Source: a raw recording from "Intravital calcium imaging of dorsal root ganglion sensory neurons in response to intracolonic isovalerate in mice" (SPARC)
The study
The authors image sensory neurons in the intact, surgically exposed L6 dorsal root ganglion of live, isoflurane-anaesthetised male and female NaV1.8-GCaMP6s mice. Isovalerate (200 μM) is given into the colon through a rectal catheter, with or without alosetron, a 5-HT3 receptor antagonist, given 10 min before, to test for serotonergic signalling.

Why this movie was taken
It is one of many recordings, from 22 males and 16 females, collected to compare neuron activity at baseline and after isovalerate, with and without alosetron. This mouse is in the alosetron plus isovalerate group. Single confocal panel; grey is GCaMP6s in NaV1.8 neurons, brighter when calcium rises. 377 frames, about 1 s apart, 0 to about 382 s; 1.66 µm per pixel. Lightly smoothed, gamma 0.7, one contrast for the whole movie, so brightness cannot be compared between movies. Movement is not corrected, so shifts or focus changes can alter brightness. The enema time and the protocol step covered are not recorded. The recording was not chosen for what it shows and may be uneventful.

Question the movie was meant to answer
Does calcium in individual L6 sensory neurons change during the recording, in which cells and when?

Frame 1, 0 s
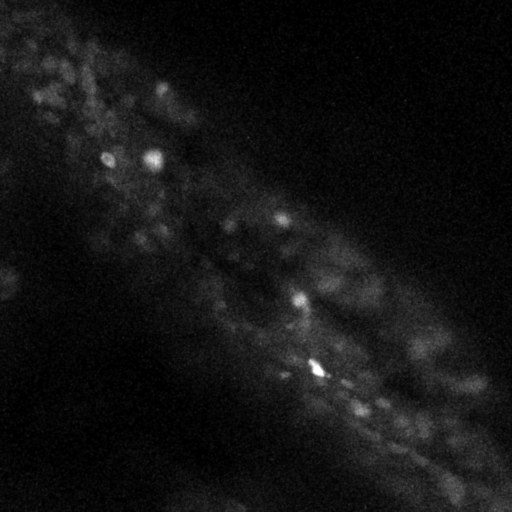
The L6 dorsal root ganglion holds the cell bodies of sensory neurons whose axons run from pelvic organs, including the colon, and other tissues to the spinal cord. Here NaV1.8 neurons, largely nociceptors, carry GCaMP6s. When a spike train invades the soma, voltage-gated channels admit calcium and the cell brightens within about a second, then fades over seconds as pumps clear it.

In other work, isovalerate, a bacterial metabolite, excites enterochromaffin cells in the gut lining, which release serotonin onto 5-HT3 receptors on nearby afferent endings. Alosetron blocks those receptors, so any isovalerate response that depends on them should shrink. Only a minority of L6 neurons supply the colon, so few cells would be expected to respond.

At this moment most somata along the ganglion are dim, consistent with low resting calcium, while a handful stand out. One has a bright rim around a darker centre, as expected when GCaMP stays out of the nucleus. Thin, beaded strands toward the lower end are probably axons. The brightest, elongated body could be an active neuron, a damaged one loaded with calcium, or autofluorescent material. One frame cannot separate activity from high expression or better focus, so this is only the starting point for each cell.

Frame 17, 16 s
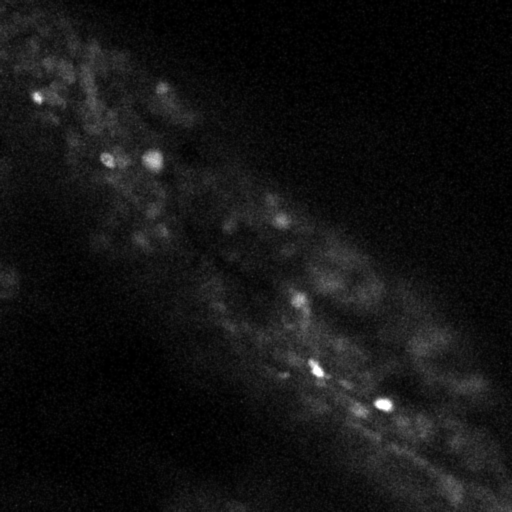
Four neurons spread along the ganglion load with calcium almost together, so they may share an input rather than fire independently. The lower one, just beyond the elongated bright body, flares at about 5 s, fades close to its starting level by 11-13 s, then rises at least fivefold within about 2 s by 16 s. This fast rise and slower decay fits separate spike bursts, with calcium cleared between them; the larger second rise probably reflects more spikes. At the upper end, a small soma begins to brighten at about 13 s and is clearly brighter at 16 s.

Two fainter somata have also begun to rise at 16 s: one beside the rim-bright cell and one on the upper margin at mid-ganglion, roughly 390 µm from the lower neuron. At that distance direct spread between neighbouring cells is unlikely, so a common peripheral drive or chance is the better guess.

Neighbouring somata keep their positions and brightness, which argues against a focus shift. The elongated body stays steadily bright, making sustained calcium loading or autofluorescence likelier than bursting. With the enema time unknown, the firing could be spontaneous or evoked, and no cell's target organ is identified.

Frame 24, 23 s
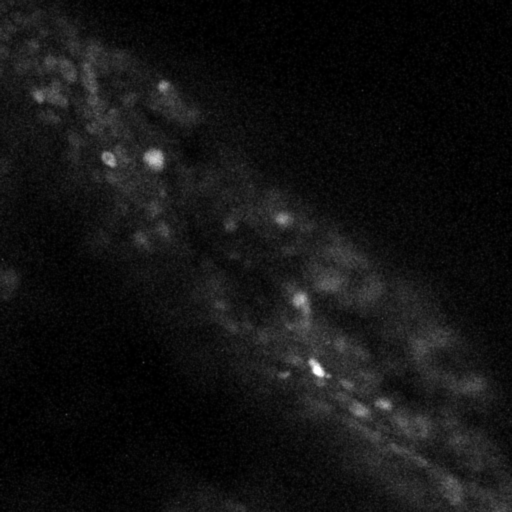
The four neurons that rose together are now clearing their calcium together, which suggests their spike bursts ended or slowed at about the same time. The lower cell stays near its peak from 16 to 18 s, loses about half of its rise by 20-21 s and then falls more gradually, until at 23 s it is close to the brightness of the soma beside it. Pumps in the plasma membrane and endoplasmic reticulum, with mitochondrial uptake, probably drive this fall; slow calcium release from GCaMP6s stretches it, so firing may have stopped before the fluorescence did. The small upper neuron stays bright through about 18-19 s and is back at its starting level by 23 s.

The soma beside the rim-bright cell and the one on the upper margin at mid-ganglion peak at about 17-18 s and dim over the next few seconds. Their rise and return while immediate neighbours stay unchanged makes them real calcium transients rather than focus drift. Peaks within about a second of each other in four separated cells favour a shared trigger, though one such coincidence could be chance. The elongated body remains bright, again unlike a bursting neuron.

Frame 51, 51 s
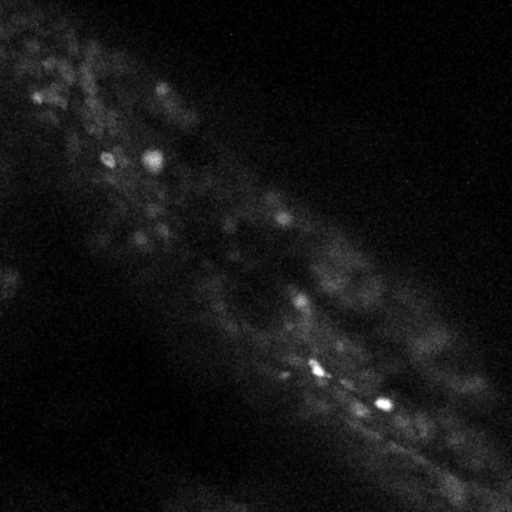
The lower neuron is firing again, so its earlier decline was a pause between bursts rather than the end of its activity. Its calcium peaks at about 27 s and 31-33 s, clears by 39-41 s, jumps to a large peak at 43-44 s, falls back by 48-49 s and surges again by 51 s to rival the elongated body. The 43 s burst is almost as large as the one at 51 s. The soma beside it shows no matching rises, which makes a focus shift an unlikely cause.

Together with the flares at about 5 and 16 s, this is irregular, repeated bursting at intervals of roughly 5-11 s, each large load mostly cleared before the next. The drive could be ongoing input from a peripheral target or intrinsic excitability; neither its source nor any link to isovalerate is visible.

The soma on the upper margin at mid-ganglion brightens again with the 43-44 s burst and weakly at 51 s, so it may be repeatedly recruited with the lower neuron. The small upper neuron is instead modestly raised around 35-42 s, while the lower cell is quiet, and the soma across the elongated body lifts slightly around 29-35 s. No other soma shows a comparable surge, so strong activity stays in one cell.

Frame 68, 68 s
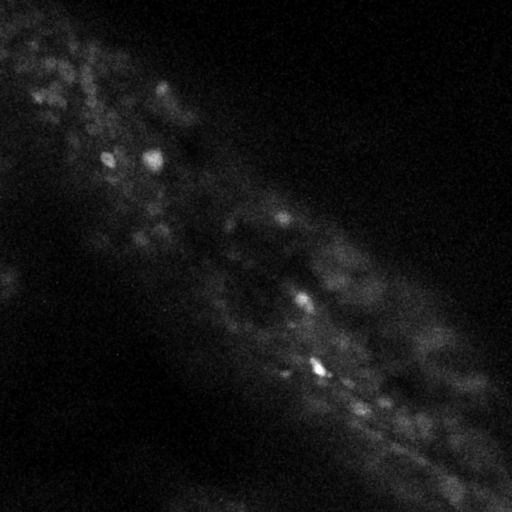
The lower neuron's large burst has ended and it is settling into its quietest stretch so far. Its calcium drops steeply from the 51 s peak by 54 s and further by 57 s, rises slightly at 59 s, then falls until by 62-68 s the cell is no brighter than the soma beside it. The steep early loss fits rapid clearance after firing stops. The 59 s bump, with the neighbour little changed, may reflect a few extra spikes, although the tissue shifts slightly in that frame.

The small upper neuron also seems to be active in modest bouts: it is bright at 51 s, dim by 57 s, lit again around 59-62 s and dim at 68 s. The two cells' fluctuations overlap only loosely, so a shared drive is not established.

The mid-ganglion soma looks brighter and longer at 57 and 68 s, but this more likely reflects movement or focus than firing. Most other somata stay steady, with no sign of recruitment.

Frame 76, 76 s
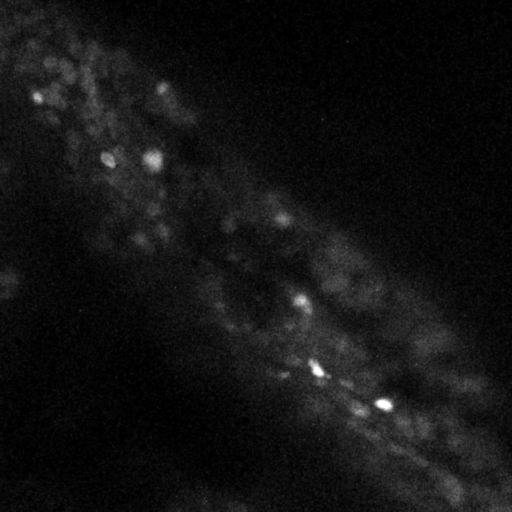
The lower neuron has ended its quiet spell with another strong burst. Its calcium stays low from 68 to 74 s, edges up at 75 s, then jumps within about a second, so that by 76 s the cell rivals the elongated body. A few spikes followed by a dense train would produce this onset, with calcium entering faster than pumps can remove it. The soma beside it stays dim and in place, so a focus shift is unlikely. The roughly 25 s since the 51 s surge, after shorter gaps before, supports irregular bursting.

Other cells join the same moment. The small upper neuron brightens clearly at 76 s, and the soma on the upper margin at mid-ganglion begins to rise. Both also rose with the lower cell near 16 s, and the mid-ganglion soma rose with it again near 43 and 51 s. Repeated rises together in cells hundreds of micrometres apart favour a shared peripheral input for part of this activity. The coupling is not fixed: the lower cell's 33 and 43 s bursts had no clear partner in the upper neuron. Most somata do not take part.

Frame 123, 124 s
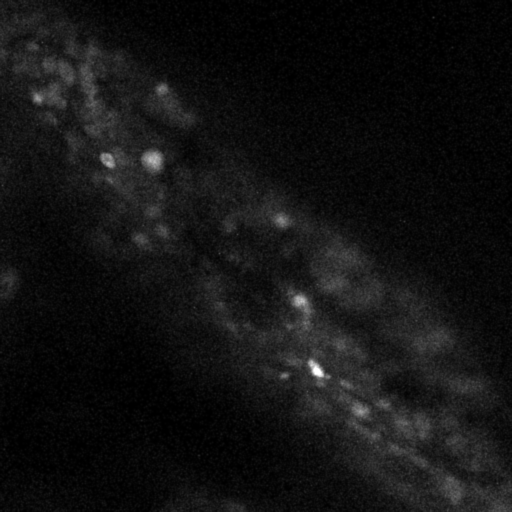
Activity moves from the lower neuron to other cells, with only one moderate burst left in the lower cell. It has cleared most of its 76 s calcium load by 84 s, fires again at about 97 s with roughly a third of the 76 s rise, and is quiet from about 104 to 124 s.

The small upper neuron, which rose with the lower cell at 76-77 s, stays high until about 84 s, peaks again near 90 s and is back at rest by 96 s. The two cells started together but stopped separately, so a shared trigger with longer firing, or slower clearance, in the upper cell fits better than either full independence or identical input.

A soma near the ganglion's upper edge then lights at 99 s and stays raised to about 120 s with several peaks, as expected from repeated bursts that arrive before the previous load is cleared. Two other cells fire once: a soma between this one and the rim-bright cell at about 99 s, and a soma just beyond the rim-bright cell at 113 s, which clears within about 5-8 s. Their neighbours change little, so firing is likelier than focus. Activity therefore appears in different cells at different times, without broad recruitment.

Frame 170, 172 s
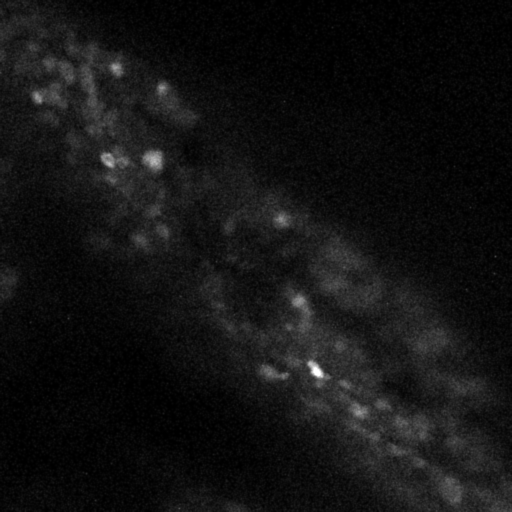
The lower neuron bursts strongly again at 130-131 s, and then several cells become active almost together near 165 s. The 130 s load is back near baseline by about 138 s. The soma on the upper margin at mid-ganglion rises with it, the upper-edge soma that was active around 99-120 s brightens briefly at 132-133 s, and another upper soma fires once at 142 s.

Between 163 and 168 s, six cells rise within about 5 s. The soma beside the rim-bright cell and a second upper-edge soma flicker at 163 s, the lower neuron fires a modest burst at 165 s, the mid-ganglion soma peaks at 166 s, the small upper neuron crests around 165-167 s, and the soma across the elongated body lights from 167 s. The soma beside the rim-bright cell then fires much harder at 168 s, and the second upper-edge soma jumps to a high level at 171-172 s.

Nearby structures stay in place, so firing is likelier than a focus shift. Such close timing in cells spread along the ganglion suggests a shared input, perhaps a contraction or other stimulus in a common peripheral target, although no target is visible. It remains a small minority of somata and cannot be tied to isovalerate or alosetron.

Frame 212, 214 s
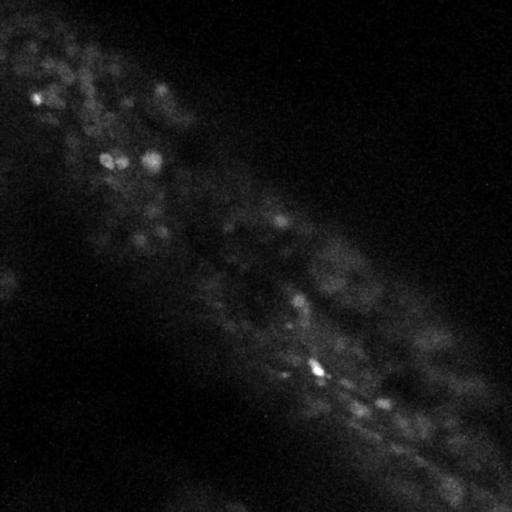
The ganglion passes through its busiest stretch, with cells firing in overlapping bouts rather than one after another. The second upper-edge soma holds a high plateau from about 172 to 199 s and then loses half of it in about 5 s, so it probably kept firing for nearly half a minute; slower calcium clearance may add to the tail. The soma across the elongated body declines more gradually and is near rest by about 190 s.

A soma toward the lower end fires three separate bursts, at 175, 182 and 194 s, each cleared within about 5 s. The soma beside the rim-bright cell fires at 192 s, then flares at 207 s to outshine its neighbour and again at 213 s before the first load has cleared. Its repeated rises beside steady cells make spiking the likely cause.

At 196-199 s a soma beside the small upper neuron brightens strongly for about 4 s, with smaller rises in the lower neuron and the mid-ganglion margin soma. The lower neuron lifts again at 206-207 s and bursts at 211-212 s, close to the 213 s peaks of the small upper neuron and the soma beside the rim-bright cell. These loose coincidences again suggest a partly shared input, with each cell's own excitability deciding how long it fires.

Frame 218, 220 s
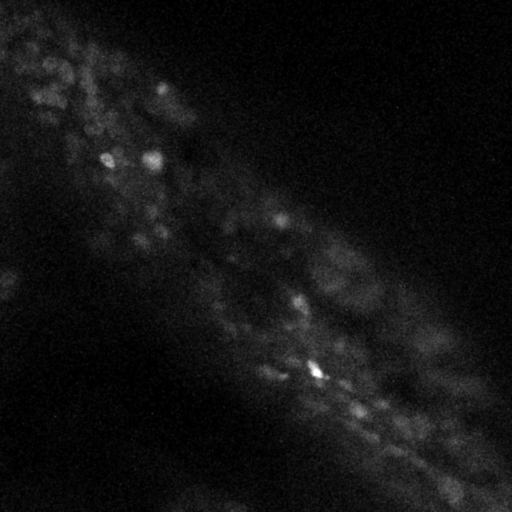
Three neurons that were loaded with calcium at 214 s are now clearing it, while another takes up activity. The small upper neuron has lost most of its signal by about 216 s. The lower neuron drops quickly by 215 s, then declines more slowly until it is dimmer than the soma beside it, and the soma beside the rim-bright cell fades to a faint outline by 220 s. With nearby somata still lit, the falls fit firing that has stopped or slowed, with different calcium loads and clearance rates probably setting each pace. Their peaks fell within about 2 s of each other at 212-214 s, as in earlier coincidences of these same cells, so a shared input is plausible, though chance is not excluded.

Meanwhile the soma across the elongated body from the lower neuron, active before from about 167 to 190 s, brightens gradually over about 215-218 s and stays raised through 220 s. Its return while the lower neuron is falling makes a real, repeated transient likely; the slow rise and plateau suggest modest continued spiking rather than one dense burst.

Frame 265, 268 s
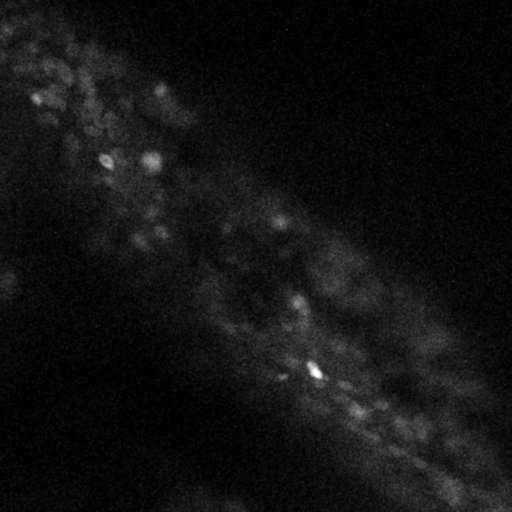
The ganglion is mostly quiet apart from repeated modest bouts in the small upper neuron and one brief event shared by four other cells. The upper neuron's calcium is raised at about 225-236 s and again around 241-252 s, is lower through the next few seconds and lifts slightly toward 268 s. This fits modest bursts, some arriving before the previous load is fully cleared.

The soma across the elongated body from the lower neuron keeps its plateau until about 229 s and then clears it. It is not finished: it lights again at 256-257 s, within about a second of a sharp burst in the lower neuron at 257 s. The soma on the upper margin at mid-ganglion follows at 258 s and the soma beside the rim-bright cell lifts weakly at 259 s. The lower neuron falls by half within about 2 s, holds a low shoulder until about 263 s and is dim by 268 s.

The small upper neuron shows no clear peak at 257 s, so it is outside this event. The other four rising within about 3 s, while their neighbours stay steady, supports a shared trigger that reaches some of the active cells and not others.

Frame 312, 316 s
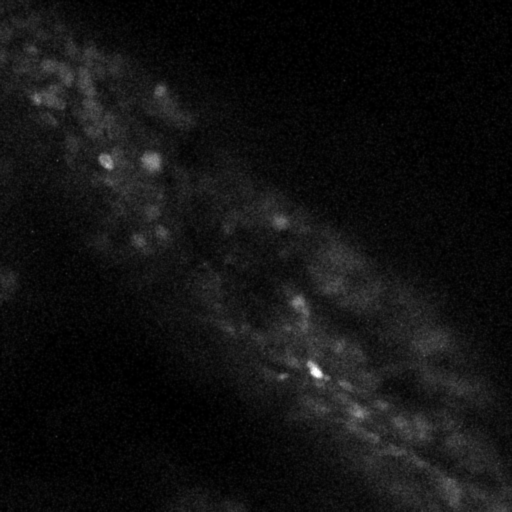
The ganglion stays sparse, with activity limited to the small upper neuron and one brief transient in another cell. The lower neuron is silent throughout, remaining dim beside its steady neighbour with no burst of any size. Its input may have weakened or its excitability fallen.

The small upper neuron has short modest rises near 273 and 282 s, then its most sustained bout of this stretch: calcium climbs from about 298 s to a peak near 302 s, stays raised until about 312 s and is back at rest by 316 s. A run of spikes that outpaces clearance for about 15 s would produce this.

As that bout fades, the soma across the elongated body from the lower neuron lights at 310-314 s, roughly doubling its signal at 312 s. Here it fires without the lower neuron, so the two cells do not depend on each other.

The elongated body stays bright while neurons around it are quiet, further favouring a non-bursting source. Without the enema time, the lull in the lower neuron cannot be credited to alosetron.

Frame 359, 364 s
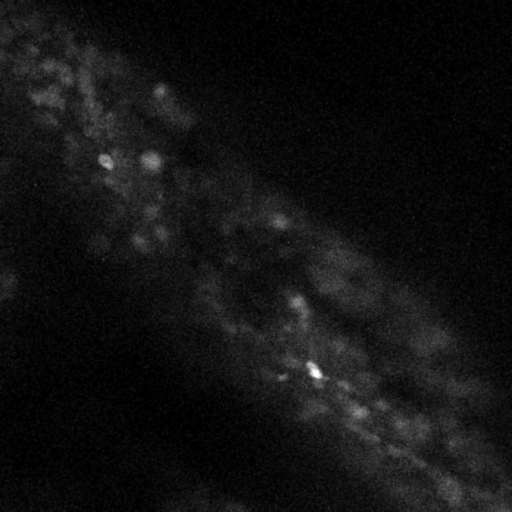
The lower neuron remains silent, but a few other cells fire in small bouts, so the ganglion is quieter rather than inactive. The small upper neuron rises modestly at about 320-322 and 334 s and peaks at 346-347 s, each time returning to the level of its neighbours, where it stays from about 351 s.

Two somata near it, toward the upper end, brighten briefly together at about 341-342 s while the upper neuron itself is dim. A faint soma beside the elongated body, on the side away from the mid-ganglion, then becomes active: its signal roughly doubles at 349-354 s and rises further at about 362 s, with partial clearance between. The elongated body and the other somata close to it do not change with it, so repeated spiking is likelier than focus drift, though the signal is weak and the outlines around it shift slightly.

The lower neuron, the soma beside the rim-bright cell and the one across the elongated body stay dim throughout. Reduced input or lower excitability could explain this, but neither can be tied to alosetron.

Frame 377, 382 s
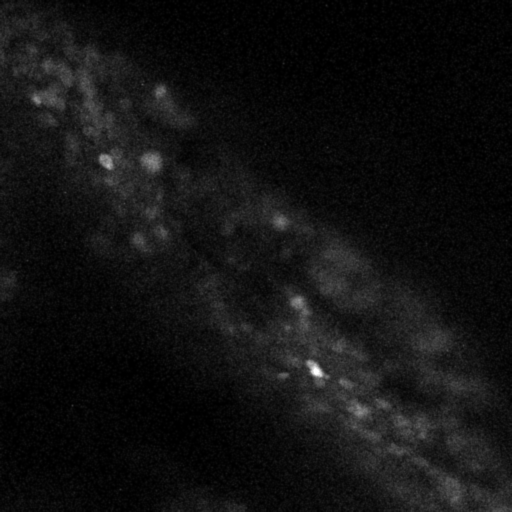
The ganglion ends the recording with only weak activity. The faint soma beside the elongated body rises again at about 365-368 s and slightly at 373-375 s, then is at rest by the end, as expected if a bout of low-rate spiking has run out. The lower neuron, the soma across the elongated body and the one beside the rim-bright cell show no burst. The small upper neuron lifts only slightly at 381-382 s; with no later frame, a new bout cannot be told from noise.

Overall, about a dozen NaV1.8 neurons showed calcium transients, most of them before about 260 s, while most somata stayed steady. Several rose within a few seconds of one another more than once, without the whole ganglion joining. Whether this is ordinary spontaneous activity, a small response to isovalerate or one reduced by alosetron cannot be decided without the enema time. Anaesthetised mice do show some spontaneous activity: about 4% of sensory neurons in one study under a different anaesthetic [PMC6625980].

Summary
NaV1.8 sensory neurons in the L6 ganglion carry signals from peripheral tissues to the spinal cord. When spikes reach a soma, calcium enters through voltage-gated channels and GCaMP6s brightens; pumps and organelles then clear the load over seconds. Here about a dozen neurons probably fired in separate bouts while most somata stayed steady. The lower neuron, beyond the elongated bright body, burst near 5, 17, 27, 32, 43, 51, 76, 97, 130, 165, 212 and 257 s, with a few smaller rises, then was silent to the end. The small upper neuron rose repeatedly, most strongly at 17, 77-84, 165, 213 and 302 s. Others joined for limited periods: one upper-edge soma at 99-120 s, another at 171-205 s, the soma across the elongated body at 167-190, 215-229, 257 and 312 s, the soma beside the rim-bright cell at 17, 168, 192, 207 and 213 s, a lower-end soma at 175, 182 and 194 s, and a faint soma beside the elongated body at 349-375 s. Several cells often rose within a few seconds of one another, notably at about 17, 77, 165 and 257 s, but activity never spread through the ganglion.

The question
Partly answered. Calcium does change in individual neurons, and the main changes are not focus shifts, because neighbouring somata stay steady. The lower neuron is clearest: its signal rises to at least five times rest in its largest bursts, falls by half in about 2-4 s, and shows no burst after about 263 s. Smaller rises in the upper neuron and in the faint soma near the end are less certain. A bright round soma near the rim-bright cell fades smoothly to about half its starting signal; focus drift, bleaching or slow calcium decline could explain that. The movie cannot show whether isovalerate evoked any transient or alosetron suppressed any, because the enema time is unknown. In the published work on this pathway, isovalerate activated about 6.5% of lumbosacral neurons in males and alosetron reduced the response [PMC13257258].

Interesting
1. Distant cells fire together more often than independent timing would predict. A soma on the upper margin at mid-ganglion, about 390 µm away, rises with many of the lower neuron's bursts. A shared peripheral input, such as contraction of a common target organ, is my best guess; a general change in excitability could also contribute. Clustered firing described after nerve injury involves adjacent cells and was not seen in uninjured controls [PMC12140901], so it fits less well. I am fairly sure of the coincidence, not its cause. Recording colon and bladder pressure during imaging would test it.

2. The lower neuron's bursting is episodic. It fires irregularly here until about 257 s, yet shows no burst in another recording of the same ganglion. Its peripheral drive or its excitability may have changed. Blocking its peripheral nerve locally during a bursting period would separate axonal input from firing generated in the soma.

3. Calcium time courses differ. The lower neuron makes sharp peaks, whereas the second upper-edge soma holds a plateau for nearly 30 s. Sustained firing, slower calcium handling or indicator level could explain this; driving both cells with identical spike trains would test it. The elongated body does neither: it stays within about 15% of its starting brightness here, close to saturation, and is equally bright in the other recording, so autofluorescent material or a damaged cell is likelier than a bursting neuron. Spectral imaging and a cell-death dye would distinguish these.

